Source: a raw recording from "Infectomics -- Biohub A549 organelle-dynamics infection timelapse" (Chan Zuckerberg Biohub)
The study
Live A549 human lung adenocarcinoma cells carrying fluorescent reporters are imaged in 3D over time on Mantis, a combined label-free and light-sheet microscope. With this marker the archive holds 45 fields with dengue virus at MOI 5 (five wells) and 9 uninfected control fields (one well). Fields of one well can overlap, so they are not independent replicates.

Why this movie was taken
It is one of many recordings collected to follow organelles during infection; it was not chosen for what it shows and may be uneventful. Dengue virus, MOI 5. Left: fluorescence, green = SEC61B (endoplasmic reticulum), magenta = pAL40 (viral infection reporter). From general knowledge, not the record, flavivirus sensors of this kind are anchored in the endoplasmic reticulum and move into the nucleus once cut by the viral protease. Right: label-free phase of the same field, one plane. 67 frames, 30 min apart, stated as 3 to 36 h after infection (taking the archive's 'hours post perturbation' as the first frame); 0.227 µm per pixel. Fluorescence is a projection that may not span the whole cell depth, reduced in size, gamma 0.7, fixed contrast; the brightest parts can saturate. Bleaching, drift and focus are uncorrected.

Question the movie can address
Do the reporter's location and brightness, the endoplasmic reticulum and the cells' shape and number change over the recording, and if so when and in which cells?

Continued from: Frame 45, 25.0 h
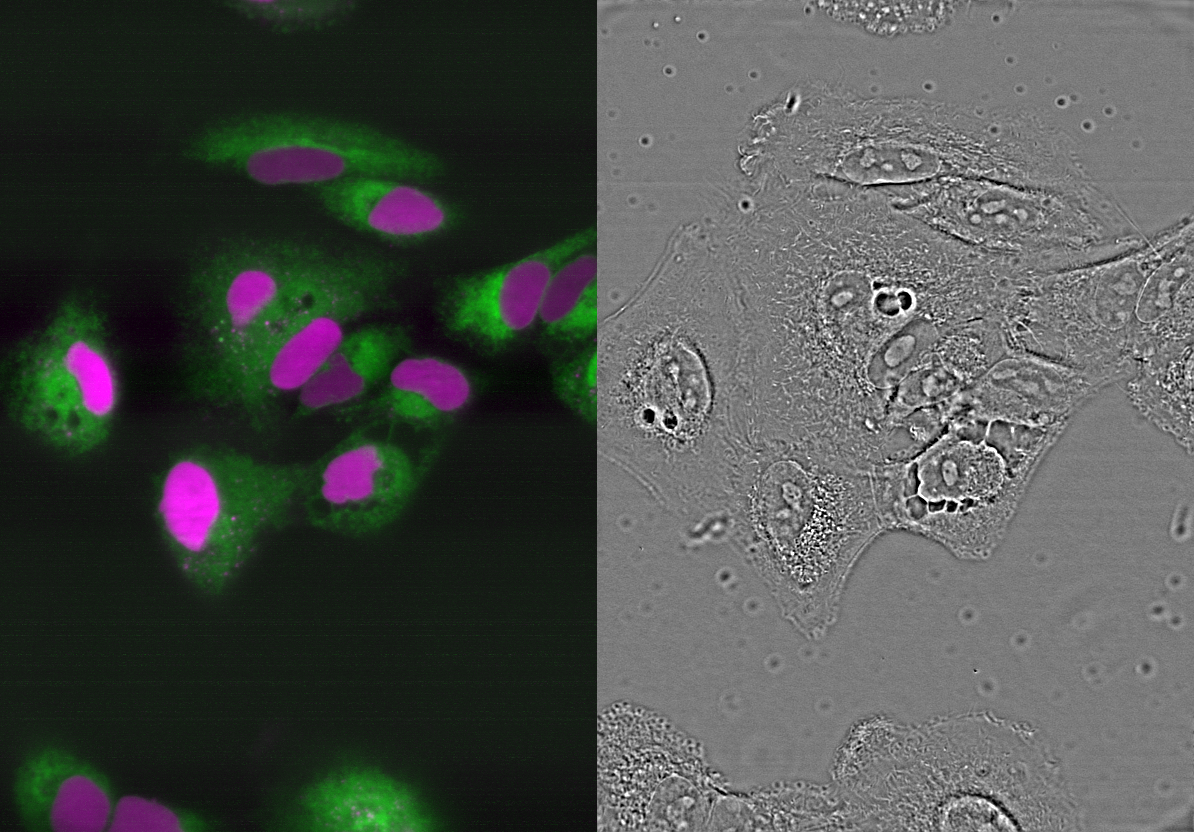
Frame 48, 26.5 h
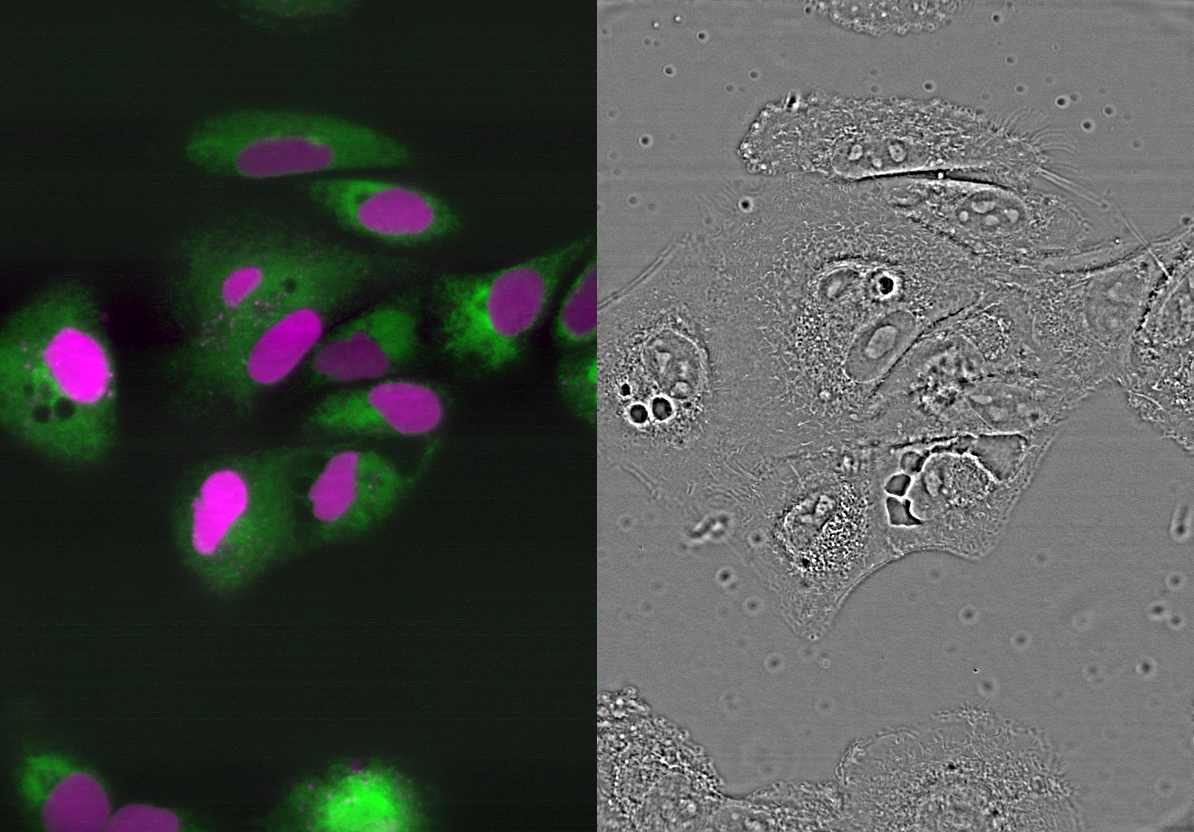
The vacuolated cell is remodelling its swollen compartments rather than dying. Many small spaces ringed its centre at 25 h, but by 26.5 h those along its lower side are gone and fewer, larger ones remain above and toward the droplet-rich cell. Fusion or shrinkage could do this. Its nucleus narrows and stays notched but keeps its pAL40, so there is no sign of envelope failure.

Nuclear shape is changing in both directions. The left-edge nucleus fills out from a strip to a broad oval while staying intensely bright, supporting compression or rotation. The droplet-rich nucleus narrows and becomes waisted from 26 h as its ER draws out of the tail and spreads toward the vacuolated cell; internal forces probably deform it. The binucleate cell's upper nucleus shrinks again while the lower holds steady, so local masking or displacement still fits.

At the island's upper margin, the dim elongated cell withdraws one end by 26 h, leaving retraction fibres. No new reporter response is clear.

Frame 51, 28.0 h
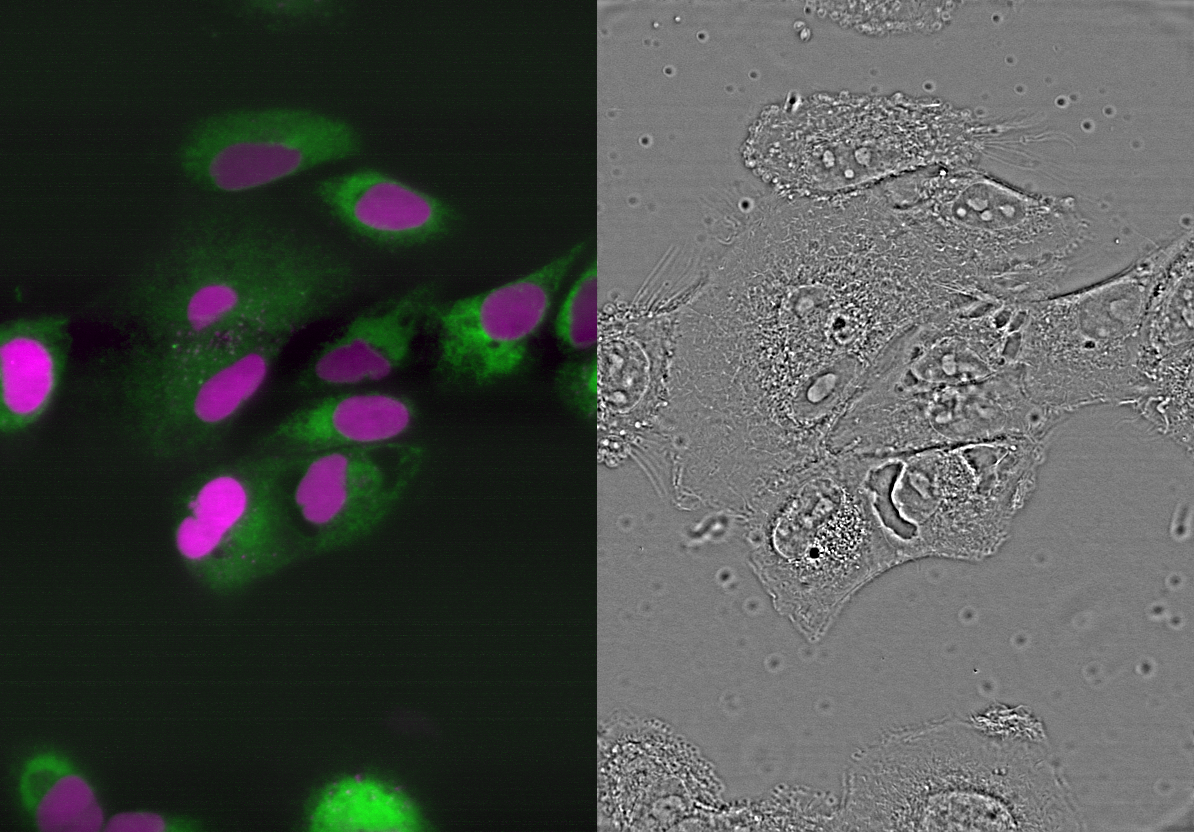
The vacuolated cell is consolidating its swollen compartments. The separate spaces on its side toward the droplet-rich cell merge by 27 h and, after shifting, form one long crescent by 28 h, favouring fusion over simple shrinkage. Its nucleus broadens again and keeps its pAL40.

The left-edge cell pulls away from the binucleate cell from 27 h and is partly out of view by 28 h, leaving retraction fibres. Its still-intense nucleus shows that a strong reporter response does not prevent migration.

In the binucleate cell, the vacuole by the upper nucleus shrinks as that nucleus rounds out, again supporting local compression or masking. Its pAL40 puncta gather between the nuclei, perhaps by transport toward the centrosome.

The droplet-rich nucleus becomes distinctly two-lobed by 27.5 h but stays bright and unbroken, so constriction is likelier than envelope failure. The SEC61B-rich daughter's nucleus is indented where ER crowds it, and vacuoles appear at its margin. No cell newly responds, divides or dies.

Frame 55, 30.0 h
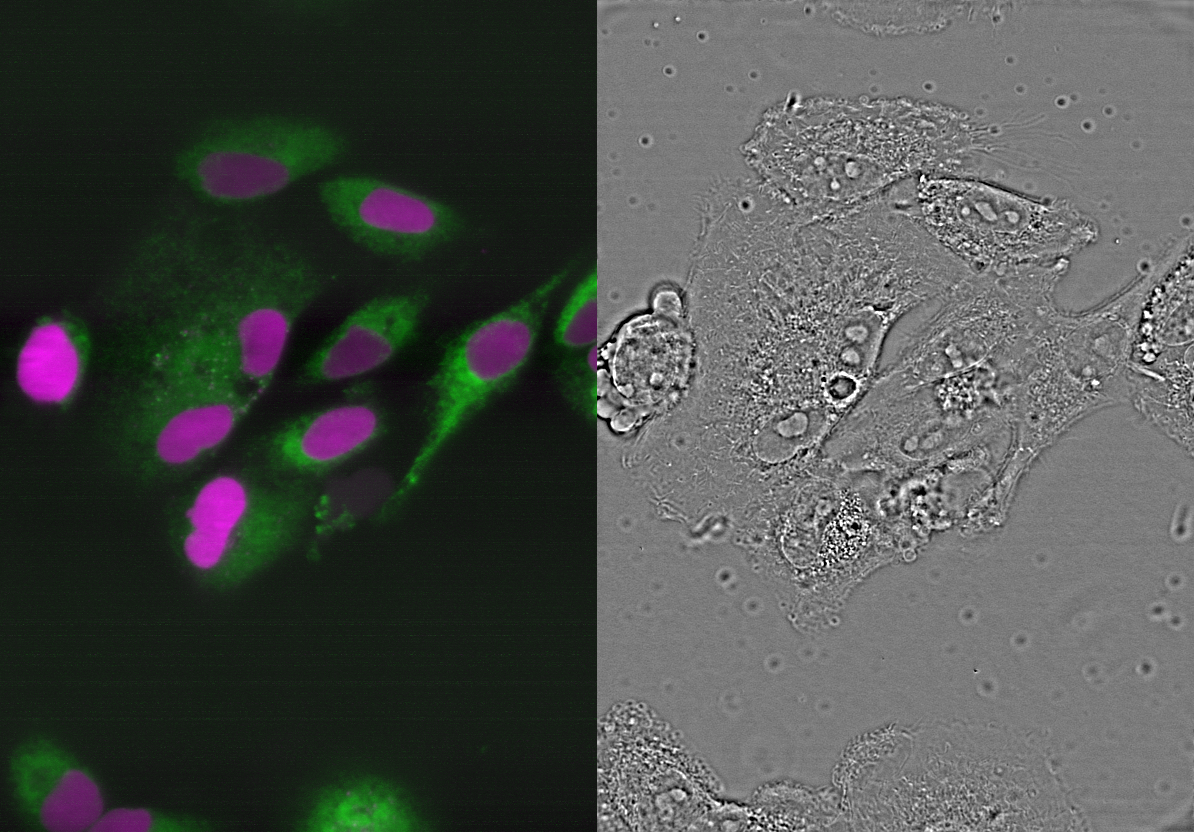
The vacuolated cell dies abruptly, probably by apoptosis. At 28.5 h it is still spread with an intact, pAL40-positive nucleus, its crescent vacuole broken into several spaces; by 29 h it is a refractile cluster of blebs containing SEC61B fragments and faint pAL40. By 30 h it has flattened beside a dim, rounded pAL40 body, so reporter has probably leaked or left the projected depth. My reading that this cell was remodelling rather than dying now looks wrong, though the binucleate cell shows vacuolation is not always fatal.

The left-edge cell may follow: between 29.5 and 30 h it rounds and blebs, its SEC61B reduced to a thin rim. Its intense nucleus remains compact, so envelope breakdown, in mitosis or death, is not yet evident.

A right-hand neighbour extends an ER-filled process along the space opened by the corpse. In the binucleate cell, both nuclei and a vacuole shift toward one margin while the upper nucleus enlarges. The droplet-rich cell survives.

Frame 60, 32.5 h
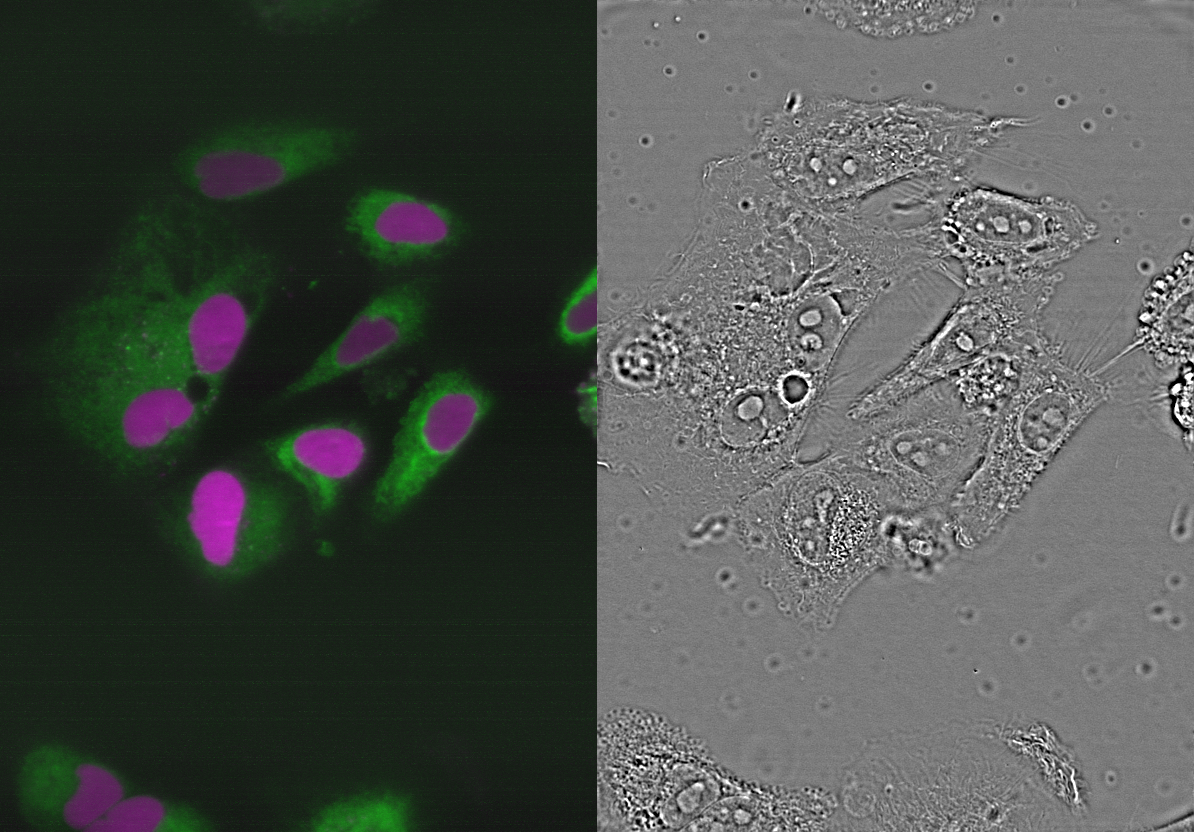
The left-edge cell dies rather than dividing. At 30.5 h it blebs violently, its SEC61B collapsed into a clump beside the pAL40 mass and reporter in surrounding blebs. By 31 h only dim SEC61B fragments remain, and the phase image shows a granular corpse. So abrupt a reporter loss fits nuclear breakdown and membrane rupture, although movement out of view or depth could contribute. This strong responder's death fits virus-induced killing, but the droplet-rich cell, also strongly labelled, survives and its two-lobed nucleus fills out as its pAL40 fades. A cell partly visible at the right edge probably dies too: it rounds up trailing fibres at 30.5 h, condenses to a granular body with clumped SEC61B by 31 h and has not respread by 32.5 h.

The binucleate cell shifts and spreads toward the corpse, its ER reaching that side by 32.5 h. Both nuclei and their ER-free vacuole move with it, and retraction fibres span the gap left behind. The SEC61B-rich daughter across the gap tapers, while the right-hand neighbour withdraws its upper arm by 32 h.

The island's upper-right cell develops perinuclear vacuoles from 31 h, and its ER draws in by 32.5 h. This resembles earlier vacuolation, whose outcome varied; its nuclear pAL40 persists.

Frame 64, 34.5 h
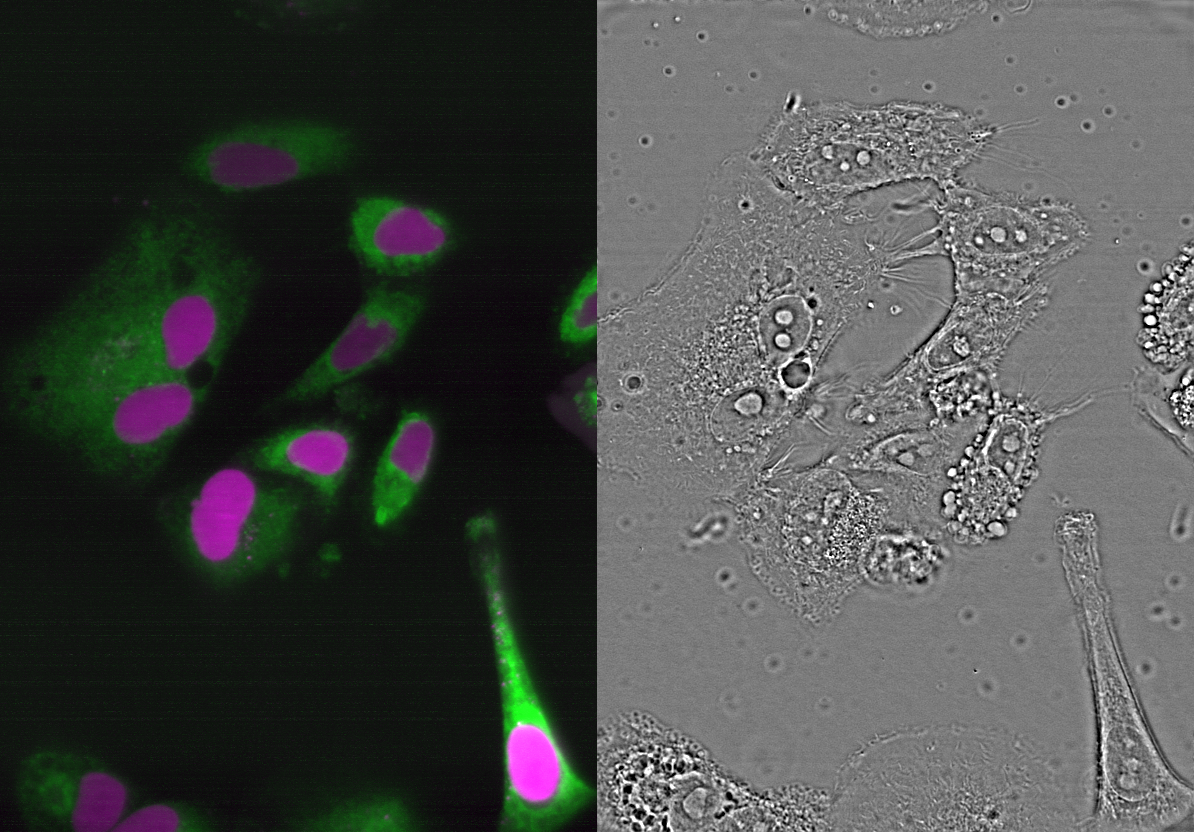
A migrating cell enters from the lower right with a strong reporter response. From 33.5 h its ruffling tip advances faster than its nucleus, drawing the cell into a long ER-filled stalk. Its pAL40-filled nucleus shows again that a strong response is compatible with motility, but its history lies outside the field, so it is not a new onset.

The right-hand neighbour becomes stressed. By 33 h it contracts, its SEC61B concentrates and its nucleus narrows; round blebs or vacuoles, apparently ER-free, line its margin through 34.5 h. Its nucleus keeps pAL40, so death is not established.

The upper-right cell instead flattens and loses most of its perinuclear vacuoles, another reversible episode. The SEC61B-rich daughter's nucleus is notched by ER from 33 h.

The left-edge corpse shifts over the spreading binucleate cell at 33.5 h and is gone by 34 h; detachment or engulfment could explain this. The droplet-rich nucleus stays bright as pAL40 puncta become clearer beside it.

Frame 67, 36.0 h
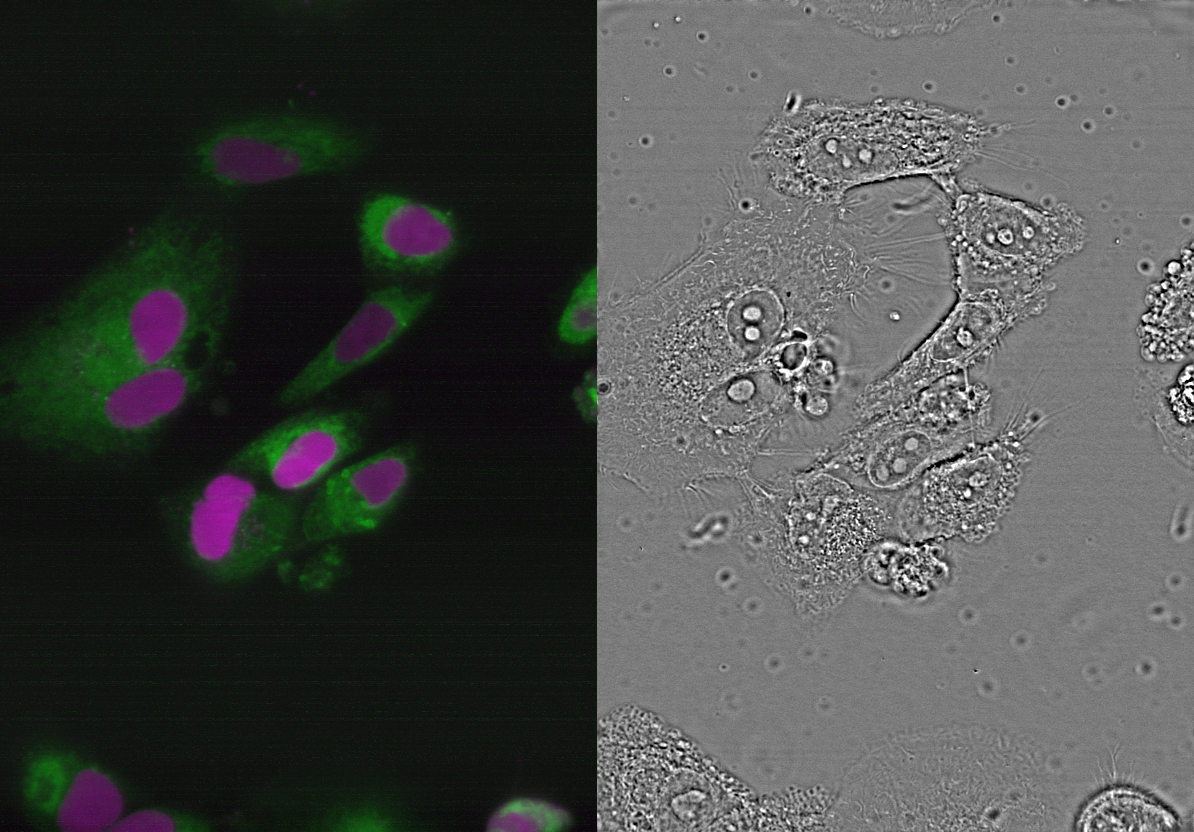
The strongly responding migrant abandons its advance and withdraws. Its ER-filled stalk thins from 35 h to a thread by 35.5 h, probably because the front loses adhesion while the cell body contracts. By 36 h the thread is gone and the partly visible cell is rounded, with retraction fibres and weaker pAL40 under SEC61B haze. Mitosis, early death or simple rounding with changed depth all remain possible.

The stressed right-hand neighbour recovers: its marginal blebs or vacuoles shrink by 35.5 h and it spreads by 36 h. Its ER opens out, though bright SEC61B rings remain, and its nucleus keeps pAL40. The SEC61B-rich daughter's notched nucleus also smooths, again favouring reversible constriction.

Refractile bodies gather from 35 h beside the binucleate cell's vacuole, perhaps corpse debris or local blebs. Its nuclei shift away and are now only about a third as bright as at their peak. The droplet-rich nucleus becomes waisted and has faded to about half the display ceiling it once reached. The lower third-division daughter goes the other way and by 36 h matches it, while her sister fades, so release or reporter supply continues unequally. Bleaching, reduced synthesis or turnover could cause the fading. At 36 h nuclear reporter still coexists with survival and broadly dispersed ER.

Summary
SEC61B marks the ER, where dengue translates and cleaves its polyprotein. A published sensor of the kind pAL40 appears to be is cut from that membrane by the viral protease and enters the nucleus from about 8 h after infection, with no rise in mock cells (PMC9640912). These A549 cells behave alike. Nuclei are faint at 3 h, climb modestly from about 6 h, and outshine their cytoplasm by 8.5 h in the two smaller neighbours and droplet-rich cell, 9 h in the binucleate cell, 9–9.5 h in both SEC61B-rich cells, 10.5 h in the left-edge cell and 12 h in the granular cell.

Three island cells divide, at 12–13, 14–15 and 19.5–20.5 h (two SEC61B-rich, then the granular one). Each loses nuclear pAL40 and regains it in its daughters, as expected when envelopes break down and re-form. Three strong responders die, probably by apoptosis, at 18–18.5, 28.5–29 and 30–31 h, and a cell at the right edge probably dies at 30.5–31 h. The droplet-rich and binucleate cells survive to 36 h.

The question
Largely yes. Reporter moves into every original island nucleus: compare 3.0 with 12.5 h. In three uninfected fields (one well) nuclear pAL40 stays at most about 0.8 of the cytoplasmic level throughout, while two infected fields from other wells repeat the shift. Expression, light or basal cleavage alone therefore explain it poorly, and infection is the likely cause, although no viral antigen is shown. Signals later fall: the binucleate nuclei to about a third of their peak and the droplet-rich nucleus to about half the display ceiling by 36 h. One third-division daughter instead rises as her sister fades. Cytoplasmic puncta also disappear in uninfected cells, and SEC61B roughly halves in both, so neither loss is an infection effect by itself. The infection-linked ER brightening reported elsewhere (PMC9640912) is not evident. ER reshapes around vacuoles (26.5 h) and moving nuclei, and fragments clearly only in dying cells. Divisions and deaths roughly balance here, whereas uninfected fields keep filling with cells.

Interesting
1. Reporter response and fate may be linked. All three island deaths were among the five cells with the brightest nuclei, while the dividing cells had weaker signals. High viral load could favour death, but two strong responders survived and one victim responded relatively late. Confidence is low with so few cells. Track many cells against uninfected controls, with caspase and dengue RNA or antigen readouts.

2. Large ER-free vacuoles preceded death in two cells but resolved in others. An uninfected binucleate cell forms similar vacuoles between its nuclei that later shrink, so vacuolation itself is not specific to infection. Ruffling suggests macropinocytosis, and impaired vacuole processing in infected cells could decide the outcome. Test with fluorescent dextran, endolysosomal markers and inhibitors of macropinosome formation or PIKfyve.

3. Nucleoli are rounder and more compact late in this movie and in the two other infected fields, but remain irregular and lobed in uninfected cells imaged the same way. Light stress alone is therefore unlikely. Dengue capsid can compromise nucleolar integrity in neuronal cells (PMC5709411), so reduced ribosomal RNA synthesis is plausible. Confidence is moderate, since phase shows one plane and nucleoli were not counted. Test with nucleolar markers and nascent RNA labelling.

